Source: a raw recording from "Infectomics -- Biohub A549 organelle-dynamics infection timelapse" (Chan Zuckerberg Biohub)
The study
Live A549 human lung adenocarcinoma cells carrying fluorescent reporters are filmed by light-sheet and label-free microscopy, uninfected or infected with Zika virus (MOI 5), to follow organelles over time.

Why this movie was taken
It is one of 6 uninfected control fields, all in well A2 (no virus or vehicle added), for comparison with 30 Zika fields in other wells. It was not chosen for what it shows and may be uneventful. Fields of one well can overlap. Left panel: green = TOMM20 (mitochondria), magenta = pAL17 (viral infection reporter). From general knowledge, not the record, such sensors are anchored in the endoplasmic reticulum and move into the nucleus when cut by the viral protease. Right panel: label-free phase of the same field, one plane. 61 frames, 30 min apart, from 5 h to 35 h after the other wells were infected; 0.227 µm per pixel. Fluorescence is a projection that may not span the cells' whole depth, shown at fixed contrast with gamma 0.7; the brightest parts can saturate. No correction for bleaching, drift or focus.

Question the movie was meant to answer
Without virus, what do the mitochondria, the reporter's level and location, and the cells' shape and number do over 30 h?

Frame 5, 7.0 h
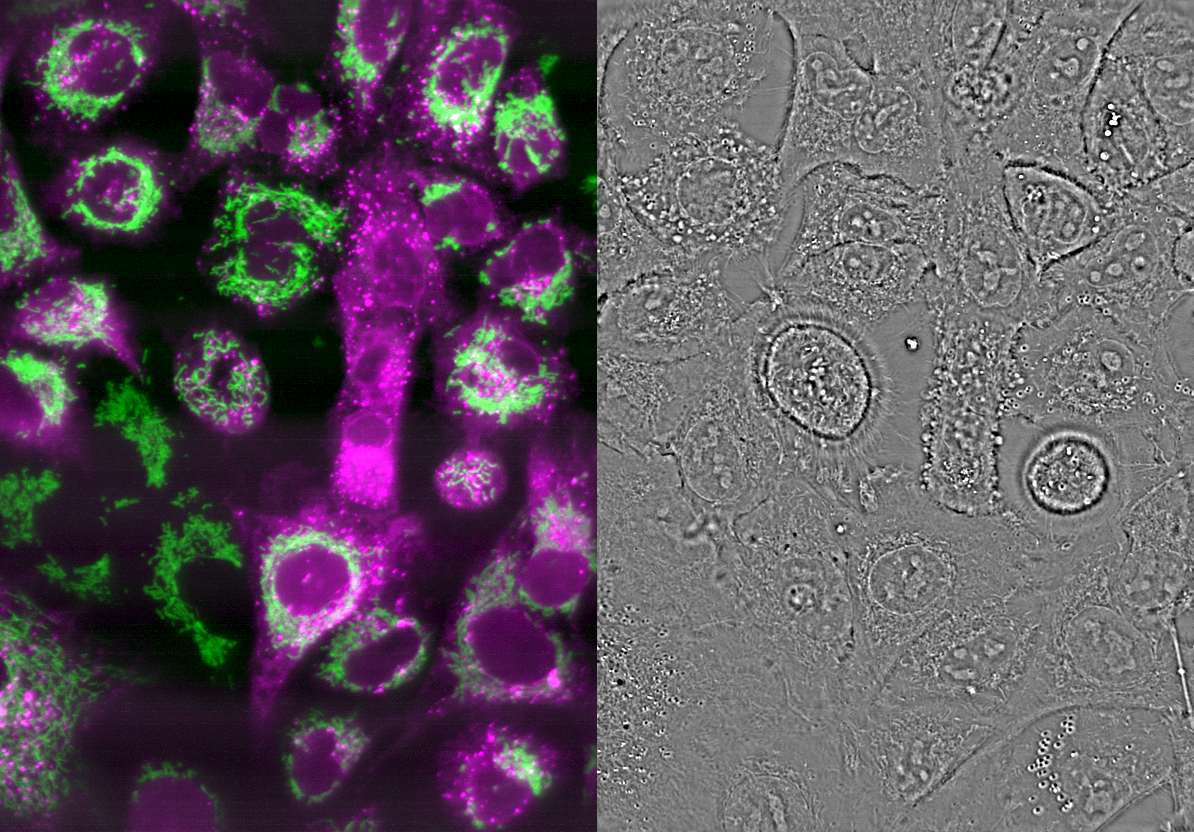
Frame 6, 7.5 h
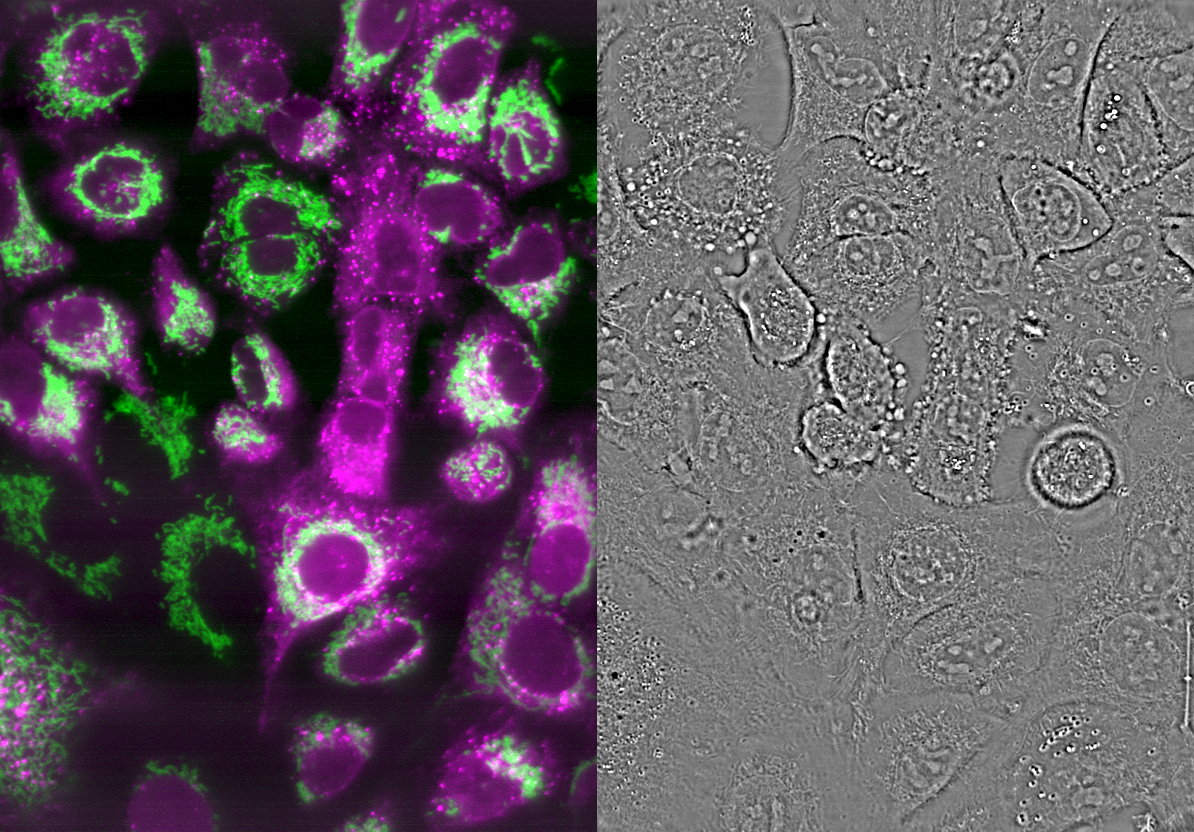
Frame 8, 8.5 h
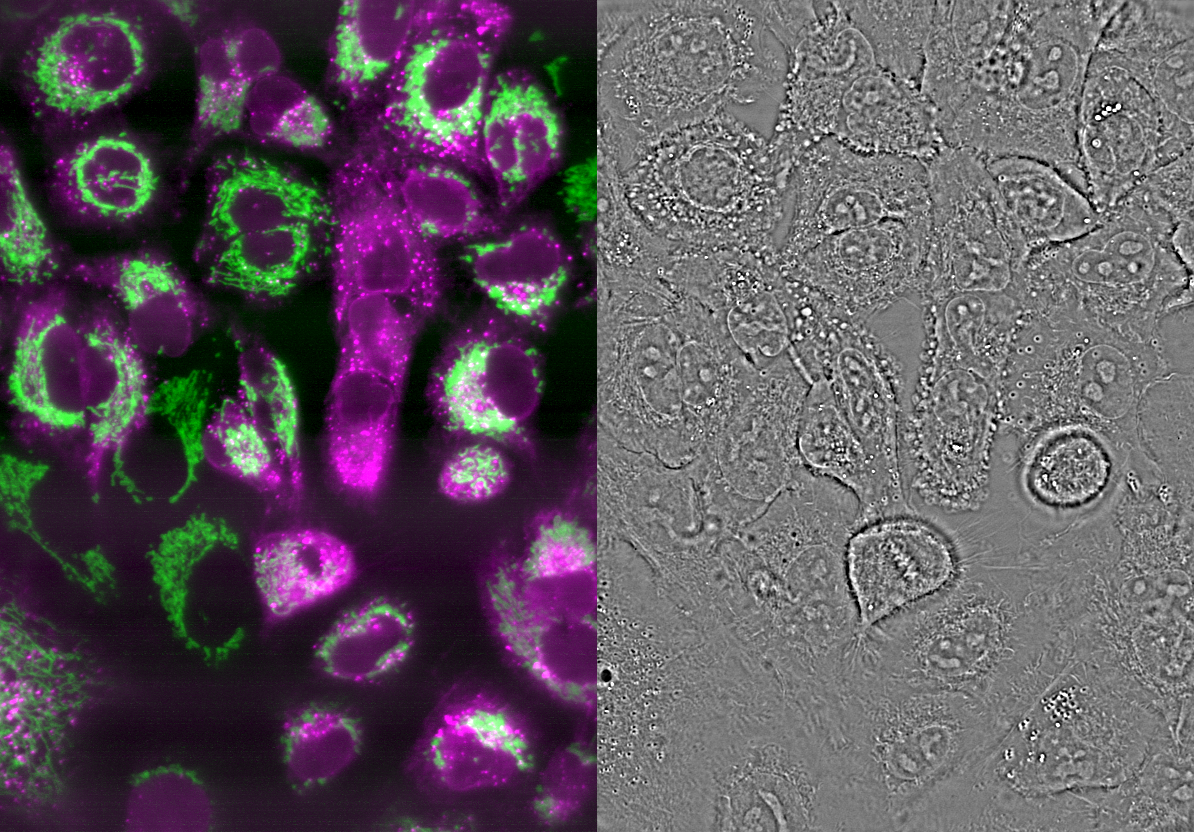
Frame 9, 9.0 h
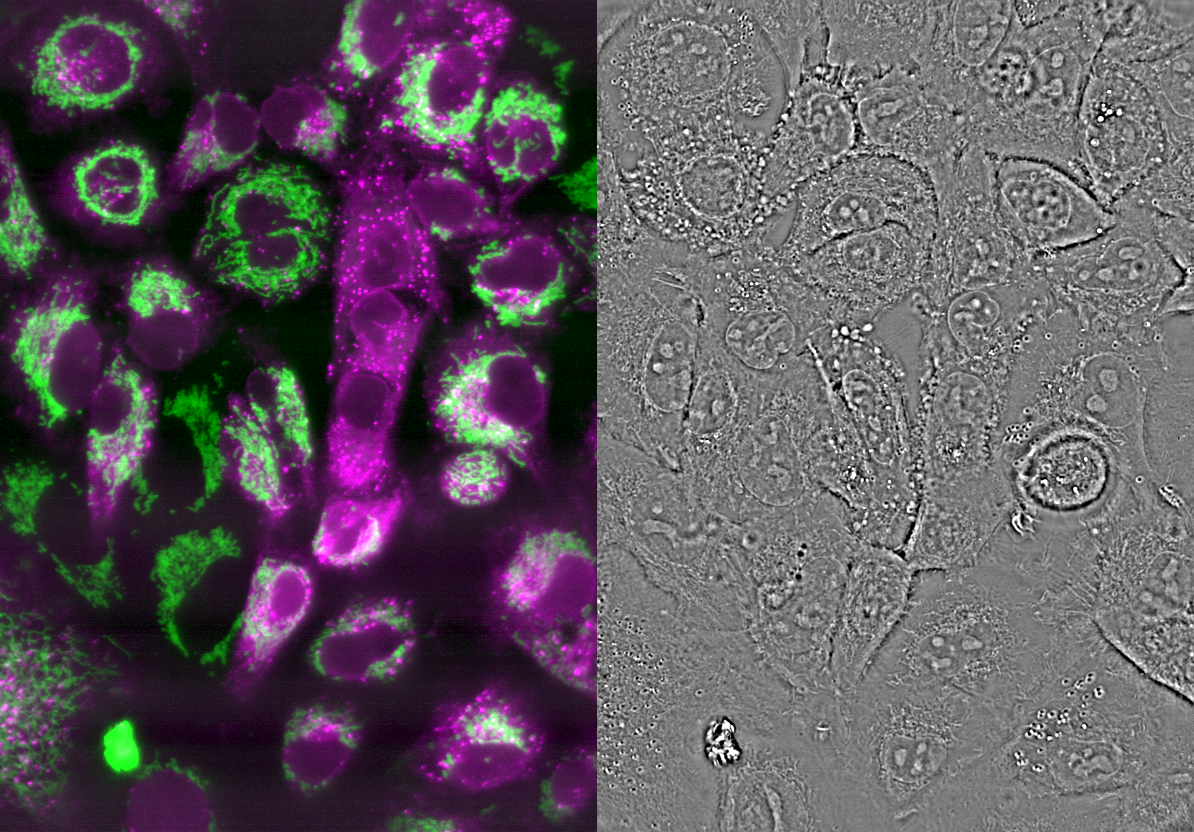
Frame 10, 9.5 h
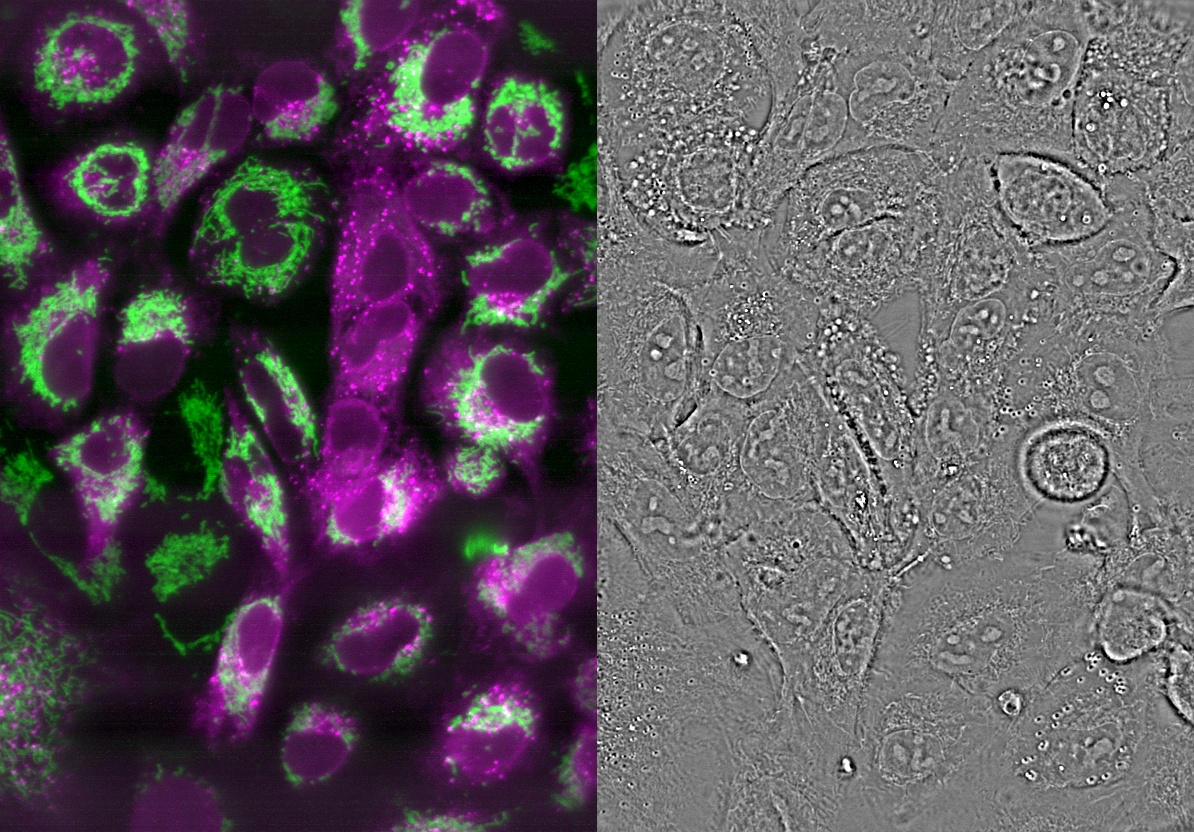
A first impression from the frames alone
All three products of the three-way division apparently survive about 27 h, and none visibly divides again. Seen: the cell rounds at 7.0 h and is three TOMM20-positive bodies at 7.5 h. The notes follow them only to about 10.5 h. In the contact sheets the two lower daughters can be followed beside the chain (separate and spread at 10.5, 12.5, 14.0, 18.5, 23.5 and 29.5 h), and the third probably lies at left centre. In the frames shown each keeps a nucleus and organised mitochondria to about 35 h, and none rounds. The neighbouring pAL17-rich cells divided again after about 16 to 22 h. Established: multipolar divisions usually mis-share chromosomes, and A549 cells carry wild-type p53, which can arrest such daughters. Inference: the progeny may be viable but arrested or slowed, rather than dying as is often assumed. The third daughter's identity is the least certain, and some frames were not shown here.

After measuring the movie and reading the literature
Three-way division: three survivors, none re-divided in 27 hours
In an uninfected culture, one large lung cancer cell with two nuclei split into three cells; all three were still present and intact-looking about 27 hours later and none was seen to divide again, but two of five ordinary neighbours also went a day without dividing, so this does not show that the three were arrested.

What could not be done comes first. Arrest needs a chromatin or p21 marker, longer filming and more families; none is available here. Repetition in other fields could not be tested: four were decoded, none inspected. The numeric rounding index did not separate mitoses from interphase daughters, so the tracking is by eye.

Animal cells normally divide in two. A cell with two nuclei often has extra centrosomes, and its mitosis may pull chromosomes three ways (established knowledge). The event described here is real. The mother has two nuclei inside one mitochondrial ring in frames 1-3, is one rounded body in frame 5 (7.0 h), and is three bodies in frame 6. The third body appears where frame 5 was empty. I followed all three to 35 h. Three of three remain; none of three was seen to round, lyse, fuse or divide in 27.5 h. The lower daughter is the least clear in frames 55-61.

The fluorescence projection could merge stacked cells, and the single phase plane could miss a micronucleus or fragment. Neither is likely to have produced the three bodies, which appear in both. Half-hour sampling hides the spindle, so "tripolar" is inferred from three products.

Arrest is not established. Of five bipolar daughters I could follow, three divided after about 16, 17 and 22 h, and two had not by 24.5 and 26 h. Three of three against two of five gives p = 0.18, and the three sisters are one family. The five were chosen because they were followable. A rough count of mitoses gives about a 60% chance that a typical cell does not divide in 27.5 h, and 14-31% for three independent cells. Crowding or light could slow all cells, though mitoses continue to frame 60.

A nearby caution: another apparent binucleate cell behaved as two units, one nucleus dividing and the other not. The present mother rounded as one body with no bystander.

No paper accompanies the data. The nearest paper I opened reports 99.4% survival after spontaneous tripolar mitosis in MCF10A, with clonal outgrowth (PMC13325660). Fates including arrest were scored in 158 HCT116 lineages (PMC13267767). What is left is one A549 family: a new case of a known kind. A useful follow-up would film three or more days with a chromatin marker, p21 staining and matched bipolar sisters.

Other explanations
1. True arrest or lengthened cycle after chromosome mis-sharing or extra centrosomes. For: 0 of 3 divided while 3 of 5 bipolar daughters did; in HCT116, death or arrest of daughters mainly follows multipolar segregation (PMC13267767). Against: one mother, p = 0.18, no marker, observation too short. 0.4.

2. Swap or wrong parentage of a body. For: 30-min gaps, motile cells. Against: A's position was empty in f5; continuous positions and nucleoli afterwards. 0.04.

3. Mother really two touching cells. For: a look-alike doublet nearby behaved so; only its upper nucleus divided at f44-46. Against: one rounded body and no bystander in f5. 0.03.

4. Missed division of one daughter, C being the least clear in f55-61; the rounding index could not exclude it. 0.03.

Light dose or crowding slowing all cells is contained in the best explanation; mitoses still occur up to f60, so the field is not fully arrested.

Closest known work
Nearest, opened: PMC13325660. Spontaneous tripolar mitosis in MCF10A (about 1-2%), 99.4% of TP cells surviving more than 24 h or to the next mitosis, clones grown at a slightly lower rate. Same: spontaneous tripolar division, survival beyond a day. Differs: another line, large numbers, progeny proliferate. What is left as new: one A549 family with all three daughters followed 27.5 h, no re-division seen. It cites Telentschak 2015 (glioblastoma; not opened) for viable daughters completing later mitoses.

PMC13267767 (opened): 158 HCT116 lineages after induced genome duplication, progeny scored died/arrested/divided; non-proliferation mainly follows multipolar segregation, yet many multipolar daughters stay viable. Differs: induced, 6 days, chromatin marker.

PMC3208627 (opened): p53 and multipolar mitosis in tetraploid cells; states most multipolar daughters die. Differs: no p53 readout here.

PMC2289843 (opened): near-random chromosome allotment in multipolar mitoses; no comparable 27 h fate in the passages read.

PMC3071733 (opened): tripolar division into three interphase daughters after chrysotile; HK2 time-lapse of 2-3 h.

PMC5287111 (abstract only): supernumerary centrosomes activate PIDDosome-p53-p21 arrest.

No A549 study tracking spontaneous tripolar daughters surfaced; the search covers only titles and abstracts of open papers.

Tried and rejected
- Numeric rounding index: overlapped between visible mitoses and interphase daughters; not used as proof.
- Neighbouring "two-nuclei" doublet (f44-46) as a second tripolar case: rejected, the lower nucleus stays in interphase while the upper makes two.
- Pale cells at f17-21: first is bipolar, second unclear.
- Upper-left division f13-14: two daughters.
- Screening four other A2 fields by eye: picture limit.
- Field overlap by template matching: correlations 0.3-0.75, inconclusive.
- Nuclear growth as a cell-cycle measure: not attempted, segmentation could not be checked by eye.

